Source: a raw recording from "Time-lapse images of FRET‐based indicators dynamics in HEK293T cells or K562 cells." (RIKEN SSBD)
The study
Clustered protocadherins are cell-surface adhesion proteins involved in neuronal self-recognition. The authors test FRET indicators of their binding between cells, comparing original with optimized linkers and matched with mismatched protocadherin pairs.

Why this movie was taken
It is one of several one-minute recordings of the matched γB2 pair with optimized linkers. Two populations of live human HEK293T cells were transfected separately, mixed and imaged 24 h later. One expresses mouse protocadherin γB2 with the donor mTurquoise2 in EC1, the other γB2 with the acceptor Venus in EC5; both lack the intracellular domain. Single-plane confocal close-up of one cell-cell contact, 60x. Both panels show the same 27.6 x 7.2 µm field: top, cyan, donor (405 nm excitation); bottom, yellow, acceptor excited directly at 515 nm, not a FRET channel. 60 frames, about 1.03 s apart, 0 to 60.9 s. Between frames 10 (9.3 s) and 11 (10.4 s), a brief 515 nm pulse was aimed at a 2.8 µm circle (not drawn), about 68% from the left and 31% from the top of each panel, to bleach Venus. Lightly smoothed, enlarged 3x (0.046 µm per pixel); fixed contrast per channel; no drift or fading correction.

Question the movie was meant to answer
Does donor brightness in the targeted spot change after the pulse, compared with the rest of the contact, as a test for FRET there?

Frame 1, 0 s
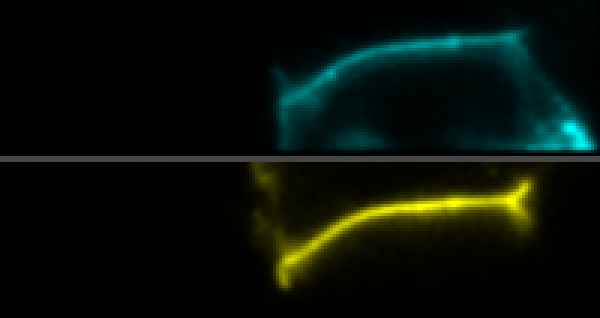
Two neighbouring HEK293T cells are holding onto each other through matched γB2 protocadherins. In other structural work, clustered protocadherins from facing membranes pair head-to-tail through EC1 to EC4, and cis contacts near the membrane can link these pairs into zipper-like arrays. This pairing should bring mTurquoise2 on EC1 of one molecule near Venus on EC5 of its partner. Without the intracellular domain, the proteins report extracellular binding with little cytoplasmic signalling.

The adhesion is already established. Donor and acceptor follow the same gently curved contact, roughly 11 µm long, and share a slightly brighter spot along it. Venus is strongly concentrated there and much weaker on the apparent free edge of its cell, as expected if partner binding traps γB2 at the junction. The donor cell probably lies below, since mTurquoise2 also marks its sides and patches inside it, perhaps protein in the secretory pathway. Its brightest patch, at the lower corner, lacks matching Venus, so it is not paired contact protein.

Colocalization does not prove FRET. If Venus is drawing energy from nearby mTurquoise2, destroying it in the targeted stretch should brighten the donor there. This frame is the baseline, with both proteins still continuous through that stretch.

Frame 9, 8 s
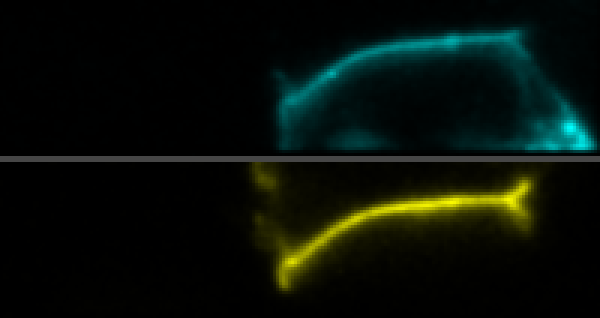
The adhesion holds steady in the seconds before the pulse. Both γB2 populations keep the same curved contact, and the brighter donor spot just beyond the targeted stretch stays in place, as expected if much of the paired protein is held in a slow-moving array. Stillness alone cannot show that individual molecules are immobile, because exchange between equally bright regions would be invisible.

Venus fades by roughly 7% along the whole contact, without a local gap. Repeated 515 nm imaging is probably bleaching it; loss of adhesion should have disturbed the contact or the donor line, and neither changes clearly. The later donor response must therefore be judged against the untargeted contact.

The donor cell also carries mTurquoise2 spots with no Venus counterpart. One lies on the sloping contact from the start; at 4 s a spot sits about 1 µm further up the slope and then slides back toward the lower end, unless these are two different spots. Another appears beside the contact's lower end at 4 s, lies on it at 5 s and is gone by 6 s. They are probably vesicles or membrane folds just inside the donor cell's membrane, not new pairing, and lie outside the target.

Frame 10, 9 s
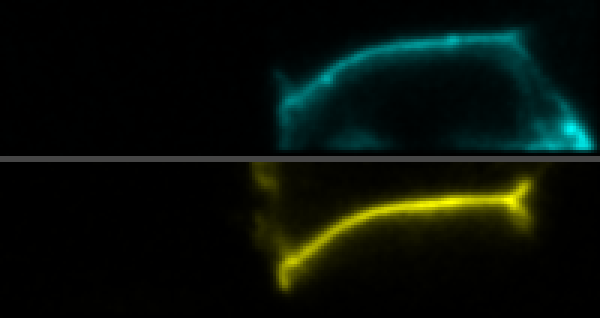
This is the last view of the adhesion before the pulse, and the paired γB2 stays put. mTurquoise2 and Venus are continuous through the targeted stretch, and their shared brighter spot just beyond it has not moved. Venus shows no local gap, so any later one there can be attributed to the bleach.

What moves is the small mTurquoise2 spot on the sloping part of the contact, well outside the target. It slips about 0.35 µm further toward the lower end in this second, continuing a slide of roughly 0.25 µm/s that has run for the past five seconds, while the Venus line beside it shows no spot or shift. A cluster locked to partners across the junction should carry Venus with it, so this is more likely a vesicle just beneath the donor cell's membrane. Several steps in the same direction make motor-driven transport more plausible than random motion, though a shifting membrane fold remains possible. It is separate from the brief spot seen at the lower end at 4 to 5 s.

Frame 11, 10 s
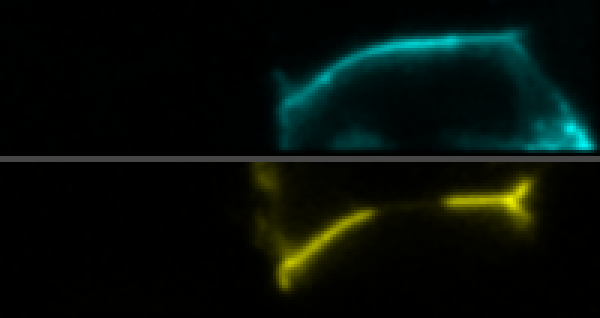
The pulse has destroyed about 90% of the Venus in the targeted stretch, and mTurquoise2 there now shines about 40% brighter, as expected if γB2 pairing had let Venus drain its energy. The Venus gap is about 3.5 µm long at half depth, centred on the target and slightly longer than the 2.8 µm circle, while the donor line brightens along that stretch and merges with the brighter spot just beyond it. Donors on the sloping contact do not change, and those at the far end gain only a few percent. The untargeted contact is not a perfect bystander, because Venus there drops by about 12% in the same second, probably from stray pulse light.

The adhesion itself has not come apart: the contact keeps its course and its donor line is unbroken, so the gap is lost fluorescence rather than lost γB2. Donor inflow or refocusing is unlikely to produce a rise so quickly and so closely matched to the gap. Two optical causes remain: bleached yellow proteins can form cyan-emitting products, and yellow-excitation light can itself brighten cyan proteins, by 10 to 15% for CFP (PMC3072413), which is well below this rise.

The gap's edges are still sharp, so little intact Venus has moved in, but this soon that says little about mobility.

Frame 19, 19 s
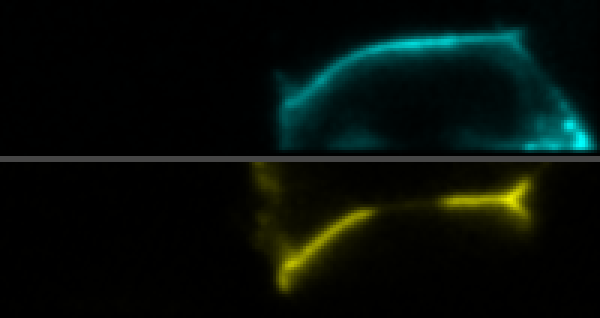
The paired γB2 proteins are staying where they are. Nine seconds after the pulse, the Venus gap keeps its length of about 3.5 µm and its edges remain as sharp. The residue inside it rises from about 13% to 16% of the neighbouring Venus, mostly within the first second or two, and then stops, so only a small fraction recovers, either mobile molecules or Venus returning from a dark state. A single-pass receptor diffusing at 0.2 to 0.4 µm²/s, as measured in HEK293T cells (PMC5579168), should have blurred those edges by more than a micrometre. Because these proteins lack the intracellular domain, direct cytoskeletal anchoring through it cannot hold them. Binding across the junction, probably reinforced by cis contacts, is the likely trap; γB4 without its intracellular domain forms ordered zigzag arrays between HEK293 cells (PMC11830823).

mTurquoise2 stays brighter in the bleached stretch than on the sloping contact. Sustained unquenching fits FRET loss in pairs that do not regain intact Venus, though a stable cyan-emitting Venus product would also persist.

The small donor spot on the slope has stopped sliding and fades, and the puncta at the donor cell's lower corner change in brightness and shape. Without matching Venus changes, these are probably intracellular vesicles or membrane folds beside a nearly static adhesion.

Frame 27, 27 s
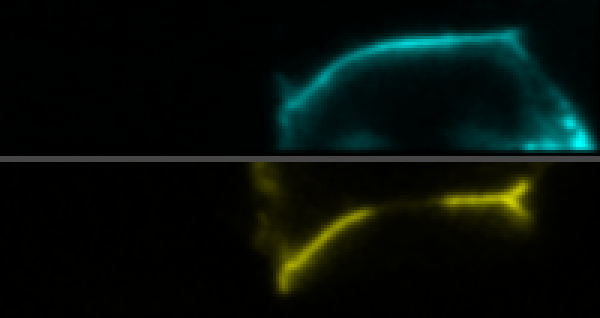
The γB2 proteins stay locked to their stretch of contact. Seventeen seconds after the pulse, the Venus gap is still about 3.5 µm long with distinct edges, and its faint residue has not clearly risen since 19 s. Free diffusion at even 0.1 µm²/s would carry molecules nearly 2 µm along the contact in that time, enough to refill much of the gap. The bleached Venus proteins are probably still bound to their partners, leaving few open binding sites for intact ones. The small Venus pool at the free edge may also limit replacement.

mTurquoise2 remains relatively bright along the gap compared with the sloping contact, so the donors there still appear unquenched. This does not show that donors stay put, because an incoming donor pairing with dark Venus would also be unquenched; only the acceptor's low mobility is well supported.

The contact itself has begun to move slightly. Its lower end has slipped roughly 0.1 µm since the pulse and the slope is bowing toward the acceptor cell, without disturbing the gap. The donor cell's corner puncta fluctuate slightly.

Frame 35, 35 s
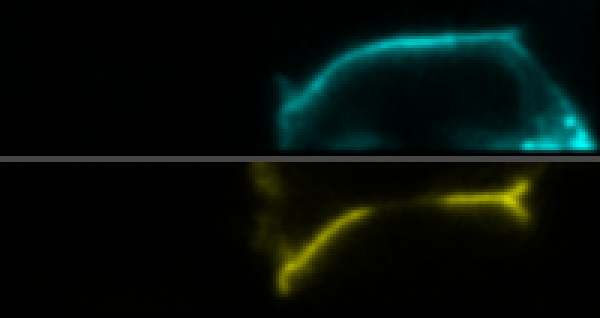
The γB2 adhesion keeps its bleached protein in place 25 seconds after the pulse, while the contact slowly changes shape. The Venus gap still measures about 3.5 µm along the contact, so its ends show no steady inward movement. The end nearer the far tip has become softer since about 30 s, whereas the other end is unchanged. If that softening is spreading, effective acceptor mobility is only about 0.002 µm²/s, roughly a hundredfold below free diffusion. Trapping by partners across the junction, probably with cis contacts, remains the best explanation.

mTurquoise2 is still brighter along the gap than on the slope, so its donors appear to remain unquenched while their partners' Venus stays dark. Gradual Venus bleaching by repeated imaging should slowly unquench donors elsewhere too, so the untargeted contact is an imperfect control over long times.

The slope keeps bowing toward the acceptor cell, by about 0.2 µm since the pulse, in both channels. The faint donor spot riding on it brightens at 34 s and moves about 0.3 µm toward the lower end between 32 and 35 s, without a Venus counterpart. It is probably the same vesicle or membrane fold, moving again.

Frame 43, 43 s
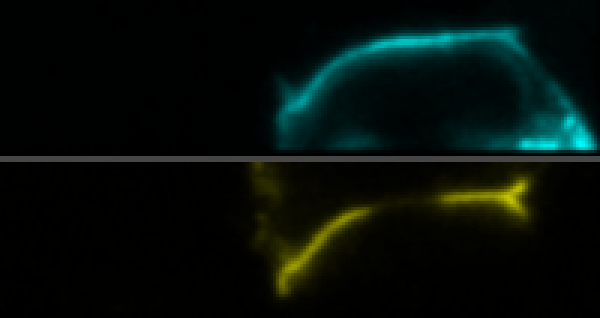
The γB2 proteins remain trapped 33 seconds after the pulse, even though the contact they sit in is moving. The lower end has now slipped about 0.3 µm since the pulse, and the slope has steepened in both channels, so the two membranes probably shift together while still bound. The Venus gap moves with the contact and is still about 3.5 µm long. Its end toward the far tip stays a little softer, but has not advanced, and effective acceptor mobility remains no more than a few thousandths of a µm²/s. The gap also shows no obvious refilling by newly delivered Venus, so turnover of paired protein is probably slow on this timescale too.

mTurquoise2 stays brighter along the gap than on the slope, still fitting donors bound to partners with dark Venus.

The donor cell itself is active. The slope's donor spot creeps toward the lower end and can no longer be separated from it by about 42 s. A small spot near the cell's lower corner shows at 40 s and is indistinct by 42 s, while the neighbouring bright punctum softens and stretches toward the free edge. These are probably vesicles or membrane folds moving or crossing focus.

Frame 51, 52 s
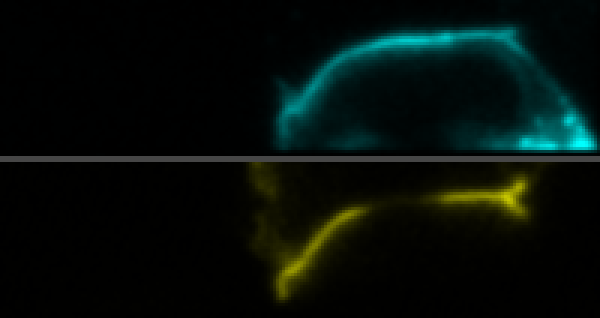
The γB2 adhesion still holds its paired proteins in place relative to the contact 42 seconds after the pulse. The Venus gap measures 3.5 to 3.6 µm, no shorter than at the start. Its end toward the far tip is clearly softer than just after the pulse, but the intervening frames show no steady advance, so at most a little local exchange is occurring. Much of the bleached acceptor is probably still bound to its donor partners, and the unbroken mTurquoise2 line, still brighter along the gap than on the slope, fits continued loss of FRET there.

The contact goes on moving as one piece. Its lower end has slipped about 0.4 µm since the pulse, the slope is steeper, and the gap has been carried about 0.3 µm toward the lower end, in step with the donor line.

The acceptor cell's weak free edge changes outline slightly, probably through small membrane movements or focus shifts. Donor material in the lower corner of its cell grows brighter and rearranges around a bright punctum that stays put. That punctum has been fairly stable through this interval, so not every bright body there is a moving vesicle. Neither change disturbs the gap, again pointing to trapping at the junction.

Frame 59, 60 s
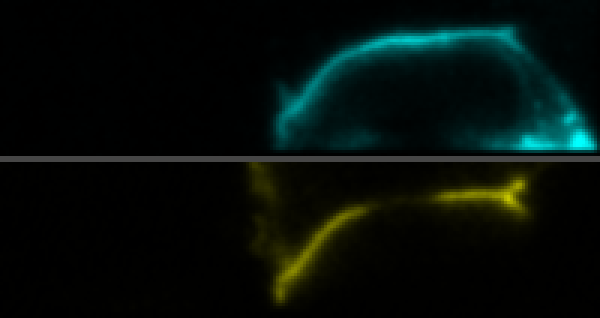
The γB2 adhesion nears the end of the recording with its bleached Venus still largely in place. Fifty seconds after the pulse the gap is still about 3.5 µm long in the contact's own length, and the softening at its far end has not progressed. That softening allows an effective acceptor mobility of roughly 0.0025 µm²/s at most, and the sharper opposite end suggests less, as expected for proteins trapped by partners across the junction.

mTurquoise2 remains about 40% brighter along the gap than before the pulse, so the donor gain has persisted. Its rapid onset and match to the bleached stretch support FRET between the matched pair; a cyan-emitting Venus product still needs a bleaching control.

The contact's lower end has slipped about 0.5 µm since the pulse. Near it, a small bend looks straighter in both channels at 60 s. The two membranes may have shifted together while still bound, though one frame cannot exclude a focus change. Donor puncta at the corner keep rearranging, probably as vesicles or folds, without disturbing the bleached stretch.

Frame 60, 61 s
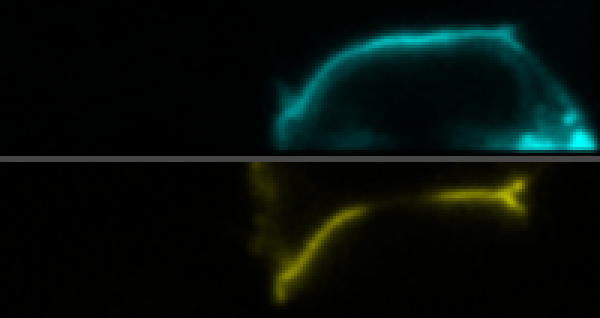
The γB2 adhesion is unchanged over this last second, so the recording ends with its bleached Venus still held in place about 51 seconds after the pulse. The gap remains about 3.5 µm long with no new refilling, and mTurquoise2 is still brighter along it than on the slope, consistent with lasting loss of FRET.

The small bend near the contact's lower end is back in both channels, so the straightening at 60 s was a brief fluctuation rather than a lasting rearrangement. Because donor and acceptor changed shape together both times, the two membranes probably flex as one bound unit there, though small focus shifts could look the same. This flicker is separate from the slow slip and steepening of the contact, which has not reversed.

In the donor cell's corner, one small punctum looks more compact while a fainter one nearby blurs out, probably vesicles or folds crossing focus. The bleached stretch is undisturbed.

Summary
Two HEK293T cells adhere through γB2 protocadherins, presumably paired across the junction, so donor and acceptor follow one contact about 11 µm long (0 s). Pairing would place mTurquoise2 near enough for Venus to drain its energy. Before the pulse, both proteins are continuous through the target. At 10 s the pulse has removed about 90% of the Venus from a stretch 3.5 µm long, and mTurquoise2 there is about 40% brighter while its line stays unbroken. The gap keeps its length to 61 s and only a few percent of the Venus returns, mostly within the first seconds, so the proteins exchange slowly, probably because partners and neighbours trap them. Softening of one gap edge allows a mobility of at most about 0.0025 µm²/s, roughly a hundredfold below a free receptor in HEK293T cells (PMC5579168).

The contact itself is not static. Between 10 and 61 s its slope steepens and its lower end moves roughly 0.5 µm. The gap and far tip shift about 0.3 to 0.4 µm, so the gap rides with the membranes. Venus on the untargeted contact loses about 12% at the pulse and fades further with repeated imaging, to roughly 35 to 45% below its pre-pulse level.

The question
Yes: donor brightness rises in the targeted stretch after the pulse. The comparison between 9 and 10 s is the strongest evidence: mTurquoise2 gains about 40% where Venus is lost, while the sloping contact gains nothing and the far end only about 4%. The difference persists to 61 s. If brightness is linear with no offset, the apparent FRET efficiency is about 27 to 29%, slightly low because some Venus remains.

Three other optimized-linker recordings give about 23 to 34%. Two recordings with the original linkers give about 15 to 18%, although Venus loss is just as complete. That argues against a fixed light-induced brightening of mTurquoise2 explaining the whole rise; CFP brightens by 10 to 15% under yellow-excitation light (PMC3072413). A cyan-emitting Venus product would scale with the amount of acceptor and is not excluded. Venus-only and donor-only bleaches and a mismatched pair would be the key controls. Later comparisons are weaker because both the untargeted Venus and the contact's shape change.

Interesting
1. The contact bends and shifts with its gap still 3.5 µm long. The two membranes may move as one unit carrying a trapped protein array; γB4 lacking its intracellular domain forms ordered zigzag arrays between HEK293 cells (PMC11830823). I am fairly sure of the shift, but less sure of the cause, since focus or whole-cell movement could contribute. Z-stacks with a general membrane dye, and bleaching of adhesion-defective mutants, would test this.

2. As Venus dims outside the target, mTurquoise2 at the far end rises by about 10%, close to what its Venus loss of over a third would release at this efficiency. The slope loses even more Venus yet its donor does not rise. Stretching of the contact there may thin the protein and hide the gain. I am confident of the Venus fading, fairly sure of the small far-end rise, and unsure of the explanation. Donor lifetime imaging and donor-only cells would test it.

3. A small donor-only spot on the slope slides toward the contact's lower end, at about 0.25 µm/s just before the pulse, then pauses, moves again and merges with that end by about 42 s. mTurquoise2 in the donor cell's corner also brightens by about 20% over the minute, without matching Venus. These may be secretory or endocytic vesicles, or membrane folds; I am unsure. Compartment markers, blocking endocytosis and volume imaging would distinguish them.

